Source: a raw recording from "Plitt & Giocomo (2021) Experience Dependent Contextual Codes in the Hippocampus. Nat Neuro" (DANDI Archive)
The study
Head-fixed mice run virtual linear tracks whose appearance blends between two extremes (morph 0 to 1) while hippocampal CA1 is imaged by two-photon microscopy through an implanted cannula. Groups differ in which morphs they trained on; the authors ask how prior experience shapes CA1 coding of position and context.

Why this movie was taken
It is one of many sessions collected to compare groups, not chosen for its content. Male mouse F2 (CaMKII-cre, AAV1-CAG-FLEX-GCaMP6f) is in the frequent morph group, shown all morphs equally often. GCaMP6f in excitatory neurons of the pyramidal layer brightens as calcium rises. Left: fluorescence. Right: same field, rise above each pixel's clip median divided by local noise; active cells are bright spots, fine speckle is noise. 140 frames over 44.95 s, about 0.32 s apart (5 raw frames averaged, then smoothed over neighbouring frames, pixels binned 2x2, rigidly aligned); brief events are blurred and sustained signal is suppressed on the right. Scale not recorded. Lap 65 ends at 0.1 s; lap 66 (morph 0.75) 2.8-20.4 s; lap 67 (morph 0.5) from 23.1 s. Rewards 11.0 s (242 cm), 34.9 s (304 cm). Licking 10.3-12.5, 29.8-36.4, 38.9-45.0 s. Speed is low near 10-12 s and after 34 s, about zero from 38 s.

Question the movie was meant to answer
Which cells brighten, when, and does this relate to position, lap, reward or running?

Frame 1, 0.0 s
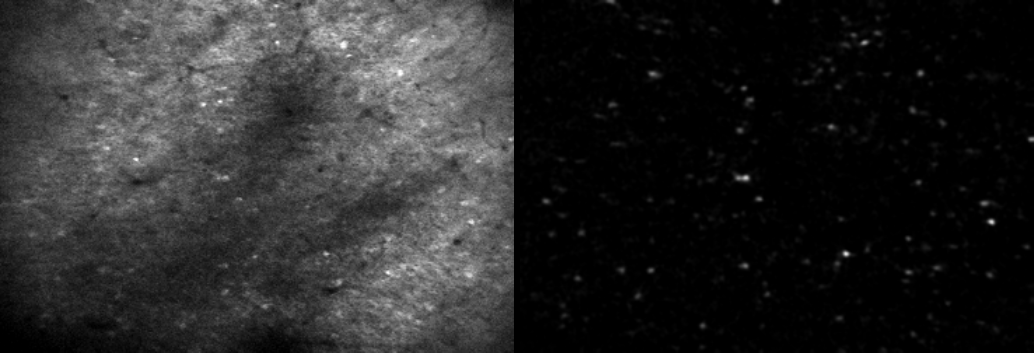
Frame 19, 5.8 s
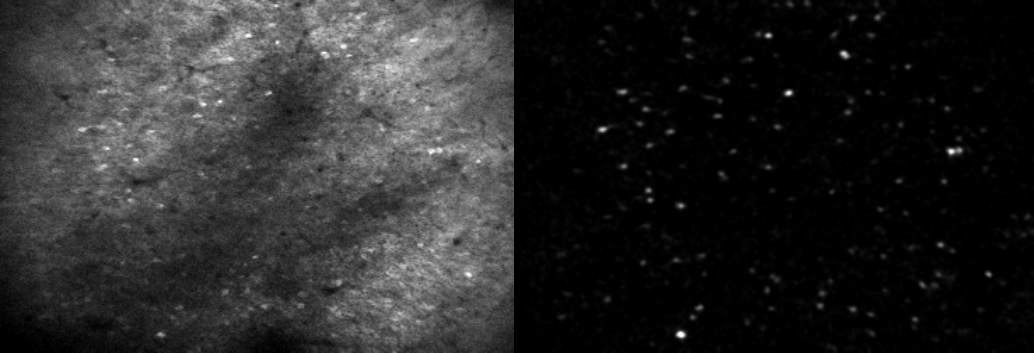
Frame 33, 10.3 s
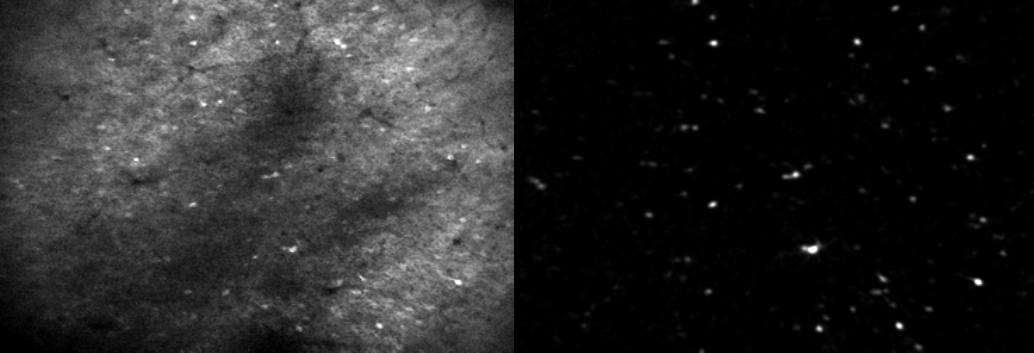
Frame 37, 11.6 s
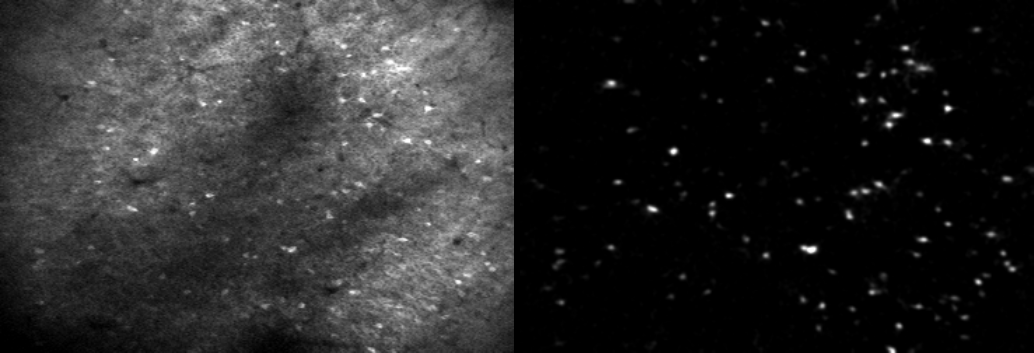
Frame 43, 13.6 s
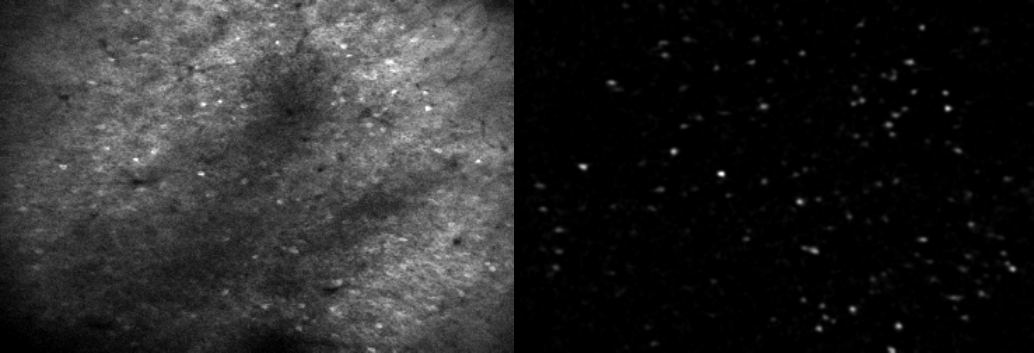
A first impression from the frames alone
The between-lap interval recalls many of the same cells, while the track laps do not. Seen: re-reading the close-ups, several spots active at 2.3 s reappear at matching places at 21.7-23.0 s. They include the cell right of the dark patch that is bright at 2.3-3.6 s, the lower-right cell, a cell near the right edge that is strongest at 21.7-22.3 s, and three or more fainter ones. A lower-left cell near the bottom edge at 1.0-2.3 s also seems to return at 21.7-22.3 s. By about 2 s into each lap (4.9 and 25.5 s) I find no matches in the close-up. This qualifies the notes, which call the cells between laps a new set and report almost no repetition on the track. Inference: CA1 may keep a reproducible code for the teleport or between-lap period while track representations differ by morph or lap. It would also be an internal control: the same cells stay in focus and detectable, so the missing repetition on the track is not a focal-plane artefact. Matches were made by eye on sparse frames.

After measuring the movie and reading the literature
Same cells fire between laps, few on track
In one recording from one mouse, 118 of 202 brain spots active in the pause between two virtual laps fired again, in much the same order, in the next pause, whereas only 27 of 217 spots active at one stretch further along the track fired again there on the next lap.

What cannot be tested comes first: why the track activity differs. The clip holds one complete lap and part of another, so track appearance, an unstable map and reward place are confounded, and both pauses last 2.7 s, so scene, time and distance cannot be separated.

What is seen is clear. Hippocampal CA1 cells fire in sequence as a mouse runs. Of 202 spots active in the first pause, 118 were active again in the second; chance is about 14%. The result holds at five thresholds (45-61%), in all four quadrants and under other baselines. The spots lie at the same pixels and peak in a similar order (rho 0.85, n=48; unmatched windows reach at most 0.62). The first pause matches one other moment of the clip only, the second pause. Averaging and smoothing act over about a second and cannot link events 20 s apart; focus and registration are flat.

On the track, 27 of 217 spots recurred at one matched stretch, and no late lap 66 frame resembles any late lap 67 frame (best r 0.09). This is weak repetition, not none: 26 spots are in register where translation gives 5-6.

The reader's account needs two more corrections. The shared sequence continues to about 60-75 cm, with newly starting cells (13 shared, 1.7 expected), and is under way in the last frame of lap 65; the clip hides its beginning. And 37 of the 118 shared spots also fire on the track. It is a lap-boundary sequence, not a pause-only code.

Generality is limited. Pauses repeat in 2 of 5 other movies. R4 repeats on track too, which shows that the method can find such repetition, and that a nominal 0.75-0.5 pair need not diverge. R3 partly agrees: 12 of 30 pause spots recur before laps of opposite morph, and those laps start alike then diverge, on only 3 shared of 14 spots. The same mouse's other session repeats little anywhere; the F5 movies show nothing but have few spots.

The kind of result is known. Sun et al. (PMC11964937, opened) report that track beginnings and ends stay correlated in CA1 while most of the rest becomes nearly orthogonal, with teleport activity closing the loop. Sosa et al. (PMC12229899, opened) follow CA1 through the teleport. The source paper could not be opened. What is left is a clean single-lap-pair example with blended tracks, and a hint from three R3 laps that a long pause disrupts the shared start. Whole sessions would settle it.

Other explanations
1. Chance: under 1%. Circular shifts, translations and five thresholds.

2. Processing (5-frame averaging, 1-2-1 smoothing, clip-median baseline, excerpting): under 2% for the pause match. Smoothing spans about 1 s and cannot link events 20 s apart; the match survives other baselines and per-cell scaling (r 0.48-0.50, next best 0.02 or less) and onsets alone (0.21). Baseline subtraction can make unmatched correlations negative, so the negative on-track values mean no match, not anti-correlation. Excerpting does hide the end of lap 65, so the true start of the shared stretch is unknown.

3. Focus or lateral movement: about 2%; flat measures and an ordered sequence.

4. Calcium decay: contributes to the tail; under 5% as sole account of the 0-60 cm match (13 newly starting shared cells).

5. Elapsed time or distance run since the lap end: about 35%, compatible with the best explanation. Both pauses last 2.7 s, so it is untested here.

6. Similar preceding laps: about 20% as contributor. In R4 the pause after morph 0.25 starts unlike the others (0.09-0.18) and converges to about 0.6-0.7; in main the last lap-65 frame already matches 20.7 s at 0.70.

7. Unstable on-track map in this mouse rather than context dependence: about 30%; see its other session.

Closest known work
Nearest: PMC11964937 (Sun et al. 2025, opened). Same: mouse CA1 two-photon imaging, two similar virtual tracks, 2-s dark teleport. They report most track regions near orthogonal across trial types while 'the beginning and end of the track remained correlated throughout training for most mice', with teleport activity closing a ring that splits into two strands. Differs: one indicator cue on otherwise identical tracks and learning across days; here blended tracks and one adjacent pair of laps.

PMC12229899 (Sosa, Plitt & Giocomo 2025, opened). Same laboratory and preparation; activity followed through a variable teleport; track-relative coding densest at track edges, reward-relative sequences extending sparsely into the teleport. Differs: moved rewards, not a shared pause with differing track activity.

PMC8137926, PMC5758554, PMC7282808: abstracts only, not opened; general remapping background.

Left as new: only the single-lap-pair example with morphed tracks, and the untested R3 hint about pause length.

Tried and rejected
Rejected: chance; motion and focus; smoothing or baseline as the source; a right-half-only effect (67/111 right, 41/91 left; all quadrants); a shifted rather than lost track map (best match anywhere 0.09). Positive control: the same analysis finds strong lap-to-lap track repetition in R4 (mostly 0.3-0.8). Not rejected: time or distance coding; unstable map; morph. My earlier wording that track cells were 'almost entirely different' was too strong and is withdrawn, because 26 of 217 are in register against 5-6 by translation. Absence in the F5 movies is weak evidence (5-20 spots per interval).

